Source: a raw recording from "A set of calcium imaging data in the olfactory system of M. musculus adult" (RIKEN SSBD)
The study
In vivo two-photon GCaMP imaging of the living adult mouse olfactory system, from sensory neurons in the epithelium and their axon terminals in olfactory bulb glomeruli to mitral/tufted (M/T) cell dendrites and cell bodies. The collection compares activity during nasal airflow (natural breathing, artificial sniffing or continuous flow) and during odors at several dilutions.

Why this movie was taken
It is trial 2 at airflow rate 50 (probably mL/min) in field posterior4, one of several repeats at rates including 50, 100, 200 and 300. It shows M/T cell dendrites in glomeruli; the GCaMP variant is not recorded. Both panels show the same 509 x 509 µm field. Left: fluorescence (gray, brighter with higher calcium), fixed contrast, lightly smoothed. Right: dF/F against the 0-9 s mean, blurred by 4 µm: black no change, red +30%, yellow +80%, white +150% or more, blue -25%, cyan -50%. There are 104 frames, 0.429 s apart, 0.0-44.2 s, as a 3-frame running mean. Airflow times are not recorded; onset near 13 s is inferred from other sampled trials, and the end is unknown. There is no motion or bleaching correction; sniffs cannot be resolved, and fast flicker or banding may be aliasing.

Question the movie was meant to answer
Does calcium in M/T dendrites change during nasal airflow at this rate, and if so, when, in which direction and in which parts of the field?

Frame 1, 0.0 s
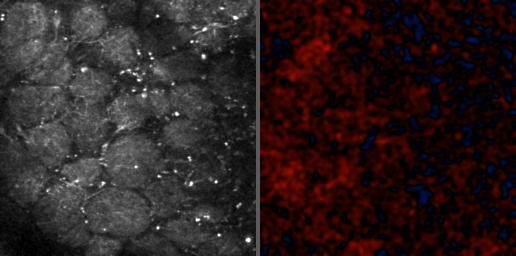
The mitral and tufted (M/T) cells each send a primary dendrite into a single glomerulus, where its tuft branches, and GCaMP reports calcium in those tufts. Here the tufts pack into rounded territories, mostly about 70-130 µm across, separated by dim gaps where periglomerular cell bodies and vessels normally lie. Thin bright processes run between some of them, probably dendrites. The compact bright specks are of unknown identity, perhaps autofluorescent deposits.

From other work, each glomerulus receives axons from sensory neurons expressing one odorant receptor type. Those axons release glutamate onto the tufts, while periglomerular and short-axon cells provide inhibition. Many olfactory sensory neurons also respond to mechanical pressure, so airflow alone could excite some glomeruli, and the inhibitory circuits could suppress others. The trial asks which effect the tufts show at this low flow rate.

At this point the network is in its pre-airflow state, with resting calcium sufficient to make most glomeruli visible. Calcium signal is slightly above the 0-9 s mean across many glomeruli, most consistently on the left side, and patchy toward the right. No glomerulus stands out with a sharp, bounded response. This small excess could be spontaneous or breathing-related activity, or early bleaching, since the baseline includes later frames.

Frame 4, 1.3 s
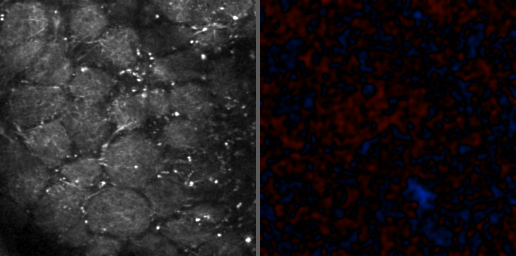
The tufts lose their small shared calcium excess and settle close to the 0-9 s mean, all before the inferred airflow onset. The decline is gradual over about 1.3 s and spans many glomeruli at once, leaving only a faint, patchy excess near the centre. A similar fall of 2-3% opens other trials of this field, so a start-of-recording effect such as rapid initial bleaching is likelier than breathing-linked drive, whose phase should differ between trials. Fading spontaneous activity could add to it.

One dim glomerular territory, beside the two large glomeruli in the lower half of the field, behaves differently. Its signal was already below its mean at the start, and the deficit becomes broader and clearer, reaching about 10%, with a weaker one appearing in neighbouring tissue below. Its tufts may be in a quiet phase, through less sensory input or local inhibition. Because the reference includes later frames, this could also mean that they become more active later in the baseline.

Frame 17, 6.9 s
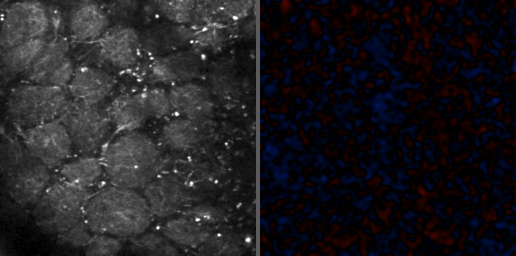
Individual glomeruli drift up and down on their own before the inferred airflow onset, while the shared calcium level sags slightly below its mean around 2-4 s and then largely recovers. The small glomerulus beside the large central one dips at 2.1-3.0 s, then sits slightly above its mean by 5.1-6.0 s. The glomerulus above the bright dendrite-like bundle rises from about 4.3 s and is clearest at 5.1 s, just as a small neighbour dips. The bundle itself peaks near 6.0 s, and nearly all of this has faded by 6.9 s.

The glomerulus-shaped boundaries suggest spontaneous input to separate glomerular modules, with M/T cells sharing a tuft's fluctuation. The opposed neighbours could reflect local inhibition, but one coincidence cannot show it. The thin bundle's rise could be partly tissue movement.

The previously low territory recovers by 4.3 s and is slightly raised at 6.0 s, so its deficit was temporary. Fluctuations of this size set the bar for any airflow response.

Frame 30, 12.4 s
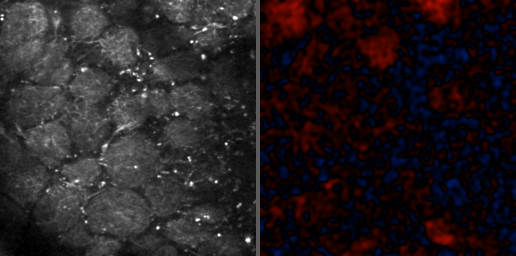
The M/T tufts enter a more active state before the inferred airflow onset, with calcium rising in selected glomeruli in at least two waves. It begins weakly at 7.7-8.6 s, and by 9.4 s it fills several glomeruli along the upper left, a group at mid-left and part of a lower-right glomerulus, roughly 5-10% above their means. Several then ease back by 10.7 s. The coarse-textured upper glomerulus is nearly quiet then, but rises again from 11.2 s to about 15% at 12.0 s and stays raised at 12.4 s. The small glomerulus beside the large central one rises only at 11.2-11.6 s.

These glomerulus-shaped boundaries and differing time courses favour separate bursts of synaptic input over a field-wide focus shift. The bursts are probably spontaneous or breathing-driven, perhaps aliased; other trials do not consistently repeat this pattern at these times, so airflow starting early is unlikely. A patch between the upper-left glomeruli stays slightly low, consistent with local inhibition. This raises the bar for calling a later airflow response.

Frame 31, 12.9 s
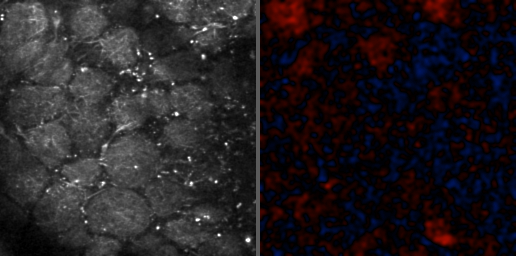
The network holds its pre-airflow pattern, with the same few glomeruli still active and no new recruitment as the inferred onset approaches. M/T tufts in the upper-left corner glomerulus, in a small territory at the top edge toward the right and in part of the lower-right glomerulus stay raised, by about 10% or less. The coarse-textured upper glomerulus weakens slightly, probably as its input wanes and calcium is cleared from the tufts.

The dim territory to its right, already patchily low at 12.4 s, becomes a little more continuously low, by only about 2-6%. Lateral inhibition from the active glomeruli could do this, but so could reduced sensory input or slow bleaching, and in such dim tissue a small loss of signal looks relatively large. These shifts barely exceed the flicker, and the running mean makes successive frames share data, so none counts as an airflow response. This mixed state, with some glomeruli already raised, is what any airflow effect must be judged against.

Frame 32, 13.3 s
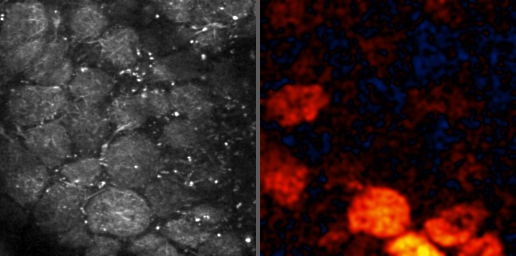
The M/T tufts of a select group of glomeruli switch on together within one frame, at the inferred airflow onset. Calcium jumps about 55% in the bottom-edge glomerulus, 45% in the large lower one, 25-30% in its lower-right neighbours and 15-20% in two at the left edge. This far exceeds the earlier waves, and the running mean probably understates the true speed and size. The same glomeruli switch on at this moment in three other trials at this rate, so the response is locked to the stimulus.

The rise fills each glomerulus and stops at its border, and the large lower one visibly brightens in raw fluorescence, while the large central one beside it stays near baseline. That argues against movement or a focus shift. Sensory axons probably release glutamate onto these tufts, with calcium entering through NMDA receptors and voltage-gated channels. In other work, airflow drives about half of glomeruli through their sensory axons, with amplitudes that suggest receptor-specific pressure sensitivity [PMC13116878]; traces of odor in the air would also fit.

The upper-left corner glomerulus and the small territory at the top edge fade meanwhile, by inhibition or simple decay. The dim upper-right territory stays slightly low, as before, so this is not a clear airflow suppression.

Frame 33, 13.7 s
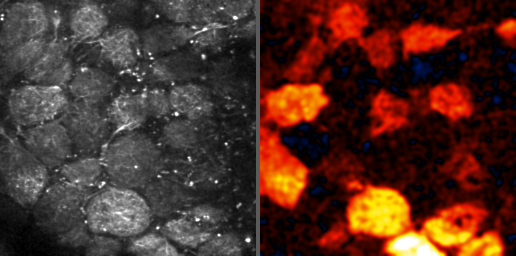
The airflow-linked excitation strengthens and spreads to a second set of glomeruli about one frame later. In the first responders M/T calcium keeps climbing, to about 125% in the bottom-edge glomerulus, 80% in the large lower one and 50-60% in the two at the left edge. Tufts along the top of the field and in two glomeruli above the large central one now rise about 20-35%, and the dendrite-like bundle begins to follow.

Later or weaker sensory input, or slower recruitment through external tufted cells, could explain the lag. Line-by-line scanning may delay the upper glomeruli artificially, but the left-edge glomerulus led two at about the same height, so some delay is probably real.

Part of the low upper-right territory flips to a clear rise, so that part was not suppressed. A small patch below it stays about 6% low and one between the left-edge glomeruli is barely below baseline, perhaps through lateral inhibition. The large central glomerulus remains near baseline, so recruitment is still selective.

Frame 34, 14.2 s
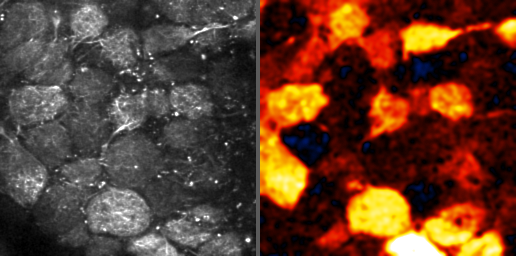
The second set of glomeruli catches up while the earliest responders near their peak. M/T calcium roughly doubles its rise in the top-edge and upper-right glomeruli, to about 65-90%, and reaches 45-55% in the two above the large central one. The left-edge pair climbs to 65-95%, but the large lower glomerulus gains less, from about 80% to 95%. Allowing for the three-frame average, that means its sharp initial burst is already passing its peak, so its input was probably brief and strongest at the start.

The thin process leaving the upper-right glomerulus now brightens in raw fluorescence along with its tuft, as does the dendrite-like bundle. If these are primary dendrites, the cells are probably firing, with spikes spreading along the dendrite and opening calcium channels, though synaptic depolarization alone could contribute.

The low patch between the left-edge glomeruli deepens slightly and covers much of one glomerulus, and a faint new deficit appears right of the large lower one. Lateral inhibition through periglomerular or short-axon cells fits, but the dips are only a few percent. The large central glomerulus still barely responds.

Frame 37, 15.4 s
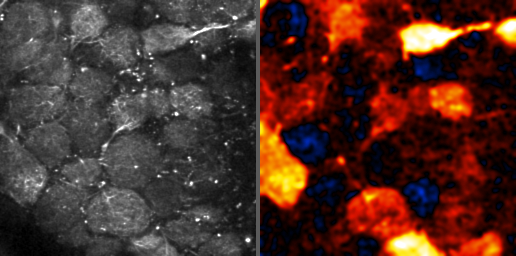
Excitation becomes transient in most glomeruli while suppression deepens in others. The large lower glomerulus falls first, from about 95% to 30%, along with its lower-right neighbours. The upper left-edge glomerulus drops to about 20%. The top-edge glomerulus and the two above the large central one peak near 14.6 s before fading. Tufts in the upper-right glomerulus instead climb to about 150% and stay high with their process, and the lower left-edge glomerulus decays slowly. One shared calcium-clearance rate cannot explain this spread, so input probably lasts longer in some glomeruli. Sensory adaptation or presynaptic inhibition of axon terminals could end it elsewhere.

The deficits between the left-edge glomeruli, right of the large lower one and below the upper-right one strengthen to roughly 10% and take on glomerular outlines; the upper-left corner is patchily affected at most. They recur in the same places in other trials at this rate, so real suppression is likelier than earlier notes allowed. Lateral inhibition that reduces tonic M/T activity fits. Loss of tonic sensory input may be likelier: in odor experiments, M/T suppression nearly always came with less glutamate [PMC8059884].

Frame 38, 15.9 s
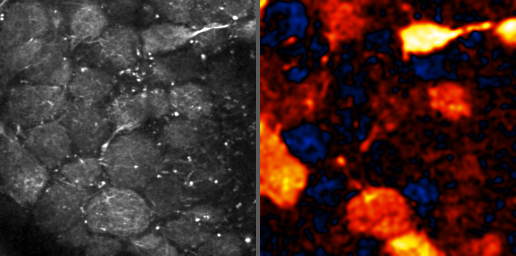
Excitation narrows to a few glomeruli as the early transients run down. The two glomeruli above the large central one drop, the left of them nearly to baseline. The top-edge glomerulus falls to about 25%, and the bottom-edge one drops from about 100% to roughly 65%. The large lower glomerulus stops falling and edges up to about 35%, so weaker sensory input probably continues there. The upper-right and lower left-edge tufts remain strongly active, with only modest decay.

Deficits now appear in more of the network: the upper-left corner becomes more continuously low, and weak patches of roughly 5% appear between the top-edge and upper-right glomeruli and elsewhere in the upper field. The deficit right of the large lower glomerulus shrinks slightly, so suppression is not deepening everywhere. Lingering lateral inhibition fits, as does a drop in tonic input; the faintest patches are near flicker.

The dendrite-like bundle stays raised while its tuft fades, perhaps from slower calcium clearance or slight tissue movement.

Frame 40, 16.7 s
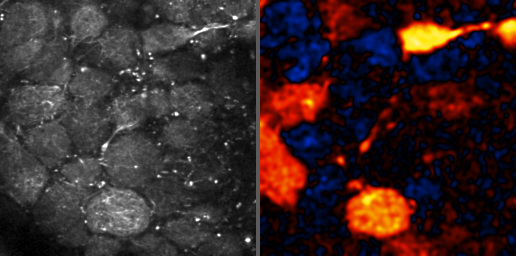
The large lower glomerulus and the upper left-edge glomerulus are driven a second time while most others keep running down. Their M/T calcium climbs over two frames, from about 35% to 55% and from about 15% to 30%, and the left-edge one brightens in raw fluorescence. The slight upturn noted at 15.9 s was therefore the start of this rise. Calcium clearance alone cannot raise the signal, so these tufts probably receive renewed sensory input, or are released from inhibition. The same two glomeruli rise again at this time in other trials at this rate, which favours a delayed phase of the airflow response over a chance breath. The bottom-edge glomerulus instead collapses from about 65% to 20%, and the lower left-edge and upper-right tufts decline more slowly, so the second drive is selective too.

Suppression spreads across the upper field: the upper-left corner, the glomerulus below it and the coarse-textured upper glomerulus, which rose to about 35% at 14.6 s, become continuously low, by about 5-10%. Its patchiness argues against bleaching and fits lateral inhibition or loss of tonic input. The older deficit right of the large lower one weakens slightly, while the one between the left-edge glomeruli holds.

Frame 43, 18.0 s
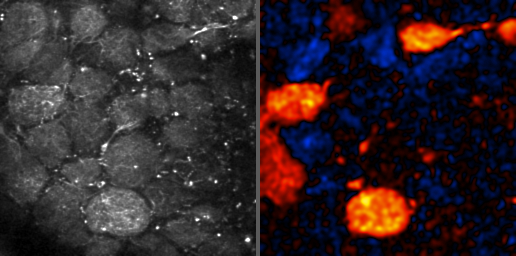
The network separates into glomeruli whose drive is sustained and glomeruli that are simply running down. M/T calcium in the upper left-edge glomerulus keeps climbing to roughly 40% by 17.6 s, then levels, and a short process at its edge stays raised with it. The large lower glomerulus holds near 50-60%. The lower left-edge tufts meanwhile fall to about 25%, and the upper-right ones from about 90% to 55%. A plateau lasting over a second needs continuing input to balance calcium clearance, so sensory axons probably keep releasing glutamate there, perhaps because airflow continues. The bottom-edge glomerulus returns to near baseline, and the dendrite-like bundle fades.

Suppression is also sorting itself out. The upper-left corner eases slightly, from about 6-7% to 4% low, while the glomerulus below it deepens to about 12% and the coarse-textured upper one holds near 10%. The deficit between the left-edge glomeruli also deepens slightly. Neighbours moving in opposite directions argue against bleaching. Lateral inhibition from the still-active upper left-edge glomerulus would fit the deficits beside it, but their proximity alone cannot show it.

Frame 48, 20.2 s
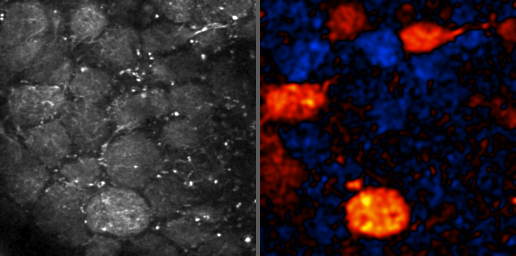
Sustained drive is now strongest in two glomeruli. M/T tufts in the large lower glomerulus ease only slightly over another two seconds, to just under 50%, and the upper left-edge ones sag from about 40% to 30%, so their sensory axons are probably still releasing glutamate. The upper-right tufts decline steadily to about 35%, and the lower left-edge ones to about 10-15%, as input wanes and calcium is cleared. The top-edge glomerulus instead rises slightly and fills more evenly, to about 20%, suggesting weak renewed drive.

The deficit between the left-edge glomeruli shrinks, while the one in the coarse-textured upper glomerulus deepens to about 15% even as the active upper-right glomerulus beside it wanes. Inhibition simply scaled to that neighbour's activity therefore fits poorly there. The upper-left corner stays weakly and patchily low. The left glomerulus above the large central one, excited earlier, now dips about 7% below baseline, and its right neighbour about 5%. Delayed inhibition or reduced tonic firing after their bursts could explain this, though slow bleaching could contribute.

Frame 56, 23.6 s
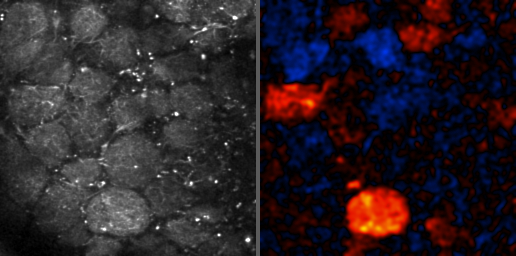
The strongly driven M/T tufts now run down at glomerulus-specific rates while weak activity reappears elsewhere. The large lower glomerulus sags to about 40%, and the upper left-edge one to roughly 20-25%, so sensory input probably continues there but is slowly adapting. The upper-right tufts fall to about 15% and their process fades with them, while the lower left-edge glomerulus nearly reaches baseline.

A patch at the top edge above the upper-right responder rises from about 21 s and reaches 15%. By 23.2-23.6 s part of a lower-right glomerulus follows, by about 8%, and tufts between the upper left-edge responder and the large central one rise by only about 4%. These rises match the pre-airflow waves in size, but the lower-right one starts at the same time in other trials at this rate, so it is probably tied to the stimulus rather than spontaneous.

The coarse-textured upper glomerulus stays about 15% low although its upper-right neighbour's activity has more than halved. This again speaks against inhibition scaled to that neighbour; reduced tonic input or slower, wider inhibition fits better.

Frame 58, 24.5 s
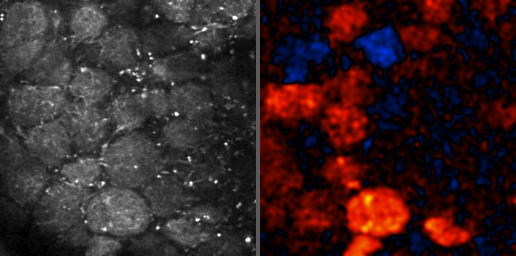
A new wave of excitation recruits glomeruli that had gone quiet or had not responded before. M/T calcium reaches about 40% within two frames in a second bottom-edge glomerulus, just below the large lower one, which ignored the airflow onset. It reaches about 25% in the lower-right glomerulus, one of the first responders, and 15-20% in two glomeruli between the upper left-edge responder and the large central one. The top-edge tufts and the small glomerulus beside the central one strengthen too, with a diffuse 10-15% rise along the lower left.

The same wave starts at 23.6-24 s in three other trials at this rate, so a chance breath or spontaneous burst is unlikely. In trials at faster airflow, the sustained response of the first bottom-edge glomerulus collapses at this moment. Airflow therefore probably ends near 23.5 s, and these tufts respond to its offset, through a change in pressure on the sensory neurons or rebound as inhibition lifts. The large lower glomerulus barely changes and the upper-right tufts keep fading, so a field-wide brightness change fits poorly.

The deficits between the left-edge glomeruli and below the upper-left corner shrink. The coarse-textured upper glomerulus stays about 15% low, so its suppression outlasts this change.

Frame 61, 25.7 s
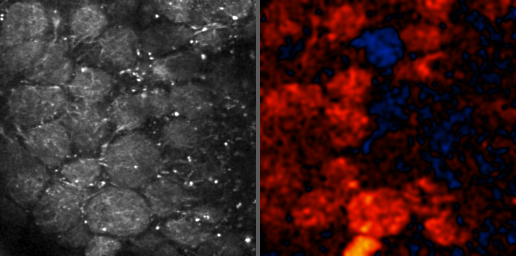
The excitation wave broadens while shifting between glomeruli. M/T calcium in the second bottom-edge glomerulus climbs to about 55%, and the small glomerulus beside the upper left-edge responder strengthens to about 25%. The lower-right responder and the large lower one meanwhile sag to roughly 20% and 25%. Opposite courses in touching glomeruli imply separate inputs, probably new drive in some as airflow-driven input wanes in others.

Formerly suppressed tissue now overshoots its baseline. The patch below the upper-right responder rises by about 25%, with a bright dendrite-like streak. The glomerulus right of the large lower one rises by 10%, most at its upper edge, and the upper-left corner by about 10-15%, so these circuits can still be excited. Returning tonic input, lifted inhibition or rebound firing could do this. The left-side rise is diffuse and thin processes appear more clearly, so a slight focus shift may contribute, but the same rises follow the same time course in other trials.

The coarse-textured upper glomerulus stays about 10% low. The left glomerulus above the large central one and its dendrite-like bundle also remain weakly low, perhaps reduced activity in the same cells.

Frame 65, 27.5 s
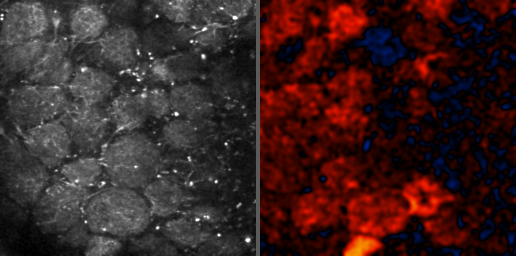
The wave after the probable airflow offset keeps moving between glomeruli: calcium in the large lower glomerulus sags from about 25% to 15% over 1.7 s, while the once-suppressed glomerulus on its right climbs from about 10% to nearly 20%. Sensory input probably wanes in one as it reaches the other late. Release from its neighbour's inhibition could help, but the rise began while that neighbour was still active, so release alone fits poorly.

The newly active tufts form a ring, raised nearly 30%, around a core raised only about 10%. Input may reach only some tuft branches at first, or the core may hold few labelled dendrites; the same ring appears at this stage in other trials at this rate, so a chance focus shift is unlikely.

The second bottom-edge glomerulus peaks just under 60% at 26.6 s and slips to about 50%. The patch below the upper-right responder peaks near 28% at 26.2 s and starts to fade, as does the glomerulus beside the upper left-edge responder, while the top-edge one strengthens to about 25%. The left glomerulus above the large central one largely recovers, whereas the coarse-textured upper glomerulus remains low, by about 7% and over a smaller area.

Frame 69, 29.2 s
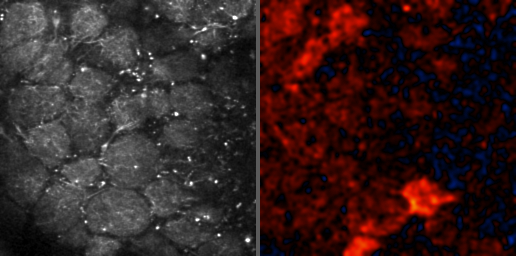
M/T excitation contracts onto the once-suppressed glomerulus right of the large lower one, where it also spreads inward. Its quiet core fills from about 28 s, reaching just over 20%, while the rim holds near 30%. Sensory input probably persists there, with depolarization or later input reaching the remaining branches. The filling weakens my earlier idea that the core held few labelled dendrites. The core also lags the rim in other trials at this rate, by differing amounts, so delayed recruitment is likelier than a small focus shift.

Most others run down: the large lower glomerulus falls to roughly 10%, the second bottom-edge one drops from about 50% to 30%, the patch below the upper-right responder returns to baseline, and weak left-side activity fades. A diagonal band below the top-edge glomerulus instead strengthens to 20-25%, so the decline is not uniform.

The coarse-textured upper glomerulus, whose deficit has been shrinking since the probable airflow offset, returns to its baseline between 28.3 and 29.2 s. Lifted inhibition or returning tonic input fits; this recovery argues against bleaching as the deficit's cause.

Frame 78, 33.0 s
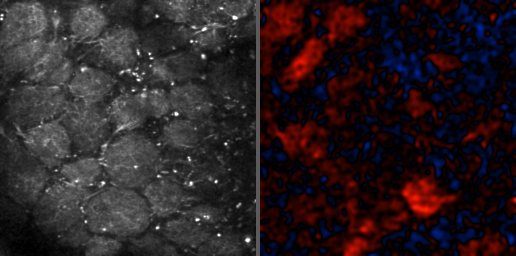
The M/T network sorts itself into a few persistently active glomeruli as the weak, shared excess around them fades. Calcium in the glomerulus right of the large lower one dips from about 25% to 15% by 31-32 s and then begins to recover, reaching nearly 20% across its whole tuft. Renewed rise after a dip needs continuing input, since calcium clearance alone could only lower it. The second bottom-edge glomerulus falls to roughly 10%.

The diagonal band ends at about 20% and separates from the top-edge glomerulus, taking on an oval outline, so it is probably one glomerulus with its own drive. The glomerulus between the two left-edge responders, suppressed during the airflow response, and a short process beside it now stand out weakly, at about 10%, no larger than pre-airflow waves. The upper left-edge responder itself is back at baseline.

Patchy deficits of up to about 7% come and go from 30.0 s in dim upper-central and upper-right tissue, so activity there is not settled. Reduced tonic input or inhibition fits, but fading of the diffuse excess could also reflect a small focus shift or bleaching.

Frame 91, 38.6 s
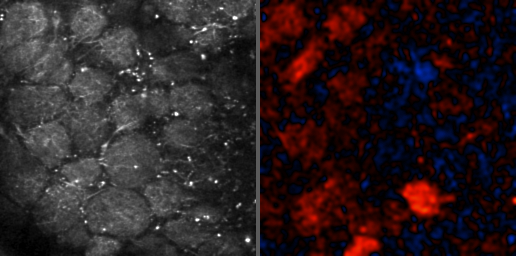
Two M/T groups stay driven while weaker excitation comes and goes around them. Calcium in the glomerulus right of the large lower one recovers from about 20% to nearly 30% over five seconds, ending stronger and more even. The second bottom-edge glomerulus climbs back from about 10% to 25%. Clearance alone would have lowered both, so they probably still receive input.

The glomerulus between the two left-edge responders, suppressed during the airflow response, fades, pulses to about 15% at 36.0-36.9 s and fades again, as the glomerulus left of the large lower one rises slowly to about 13%. The upper-left corner, top-edge tufts and diagonal glomerulus dip around 36 s and recover by 37.8 s, so these modules are not following one field-wide brightness change. Breathing-linked or spontaneous input fits these small, pre-airflow-sized swings, which other trials do not repeat at the same time.

The upper-central deficit waxes and wanes: about 13% low near 34-35 s, gone by 36.9 s, and back to about 12% low in a compact patch by 38.6 s. Its reversal argues against bleaching and fits fluctuating tonic input or inhibition. The large central glomerulus stays within about 2% of baseline.

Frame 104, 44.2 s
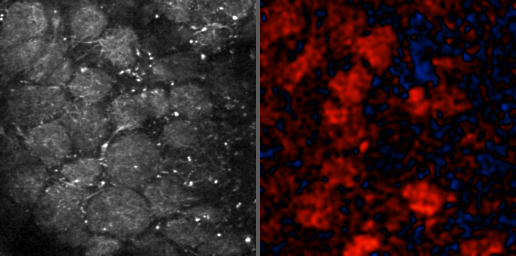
The M/T network ends the trial in a fresh wave of weak excitation, not back at rest. Calcium in the coarse-textured upper glomerulus and the one below it creeps up from about 40 s, then reaches roughly 15-20% by 44.2 s, joined more weakly, at about 10%, by the territory beneath and the small glomerulus beside the large central one. A small glomerulus just below the upper-central deficit switches on earlier, by 42.5 s, and reaches about 25% while that deficit persists, so suppression there is local.

The glomerulus right of the large lower one eases from nearly 30% to about 22%, and the diagonal glomerulus fades slightly, so the wave is not field-wide brightening. Breathing-linked or spontaneous input probably drives it, since its size is close to that of pre-airflow waves and other trials do not repeat its pattern. The steady rise right of the large lower glomerulus is different: it lasts to the end of other trials too, so it is probably a slow after-effect of airflow.

Across the trial, the clearest airflow-linked effects are the fast, selective excitation near 13 s, the patchy suppression that followed and the second wave near 24 s, probably at airflow offset.

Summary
Sensory axons excite M/T tufts glomerulus by glomerulus, and local interneurons can suppress them; GCaMP reports the resulting dendritic calcium. Before 13 s, glomeruli fluctuated separately, by about 15% at most. At 13.3 s a select group switched on together, and a second set followed at 13.7 s, some eventually rising more than 100%. Most transients ran down by about 16-17 s, but the large lower glomerulus stayed raised for over 10 s, and the upper left-edge one declined, rose again and lasted nearly as long. Meanwhile other glomeruli fell about 10-15% below baseline, through lost tonic input or inhibition. At 23.6-24.5 s a second wave excited a partly different set, led by a second bottom-edge glomerulus that had ignored the onset, and several suppressed glomeruli overshot their baseline. One of these, right of the large lower glomerulus, stayed raised to the end, while weaker activity shifted between others.

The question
The movie answers yes. M/T calcium changes in both directions: selective increases at 13.3-14.2 s fill lower, left-edge and then upper glomeruli far beyond earlier fluctuations, while the large central one barely responds. Decreases follow more slowly, from about 15 s, in the upper-left, upper-central and left-edge tissue and briefly right of the large lower one. Their glomerular outlines argue against movement or bleaching as the main cause.

The onset, the second rise near 17 s, the suppression and the wave near 24 s all recur in three other trials at this rate, whereas earlier and later fluctuations mostly do not. At faster airflow one sustained response collapses near 23.5 s, so airflow probably runs from about 13 to 23.5 s, and the second wave is probably an offset response. These times remain inferred, and the pixels cannot separate pressure from trace odor.

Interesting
1. The coarse-textured upper glomerulus was raised at 12 s, rose to about 35% at 14.6 s, then stayed about 10-15% low until 25.7 s and recovered by 29.2 s. I am confident of the reversible suppression, less of its cause: in odor experiments M/T suppression mostly accompanied reduced glutamate, with little evidence for lateral inhibition [PMC8059884]. Imaging glutamate and M/T calcium together, with and without GABA-receptor block, would separate lost input from inhibition.

2. Responders differed in onset and duration, from brief transients to over 10 s, and some answered mainly the probable offset. At rates 200 and 300 the first bottom-edge glomerulus stayed active throughout the flow, and at 300 the large lower one fell below baseline after its first burst, so flow rate may change the time course and even the sign. Receptor-specific pressure sensitivity could explain this [PMC13116878]. Faster imaging with filtered air and recorded airflow and respiration would test it.

3. The glomerulus right of the large lower one went from suppressed to active, first as a ring (27.5 s), then throughout (29.2 s). Its core also lagged in other trials, so tuft branches may receive input at different times; volumetric imaging with a calcium-insensitive marker would test it.

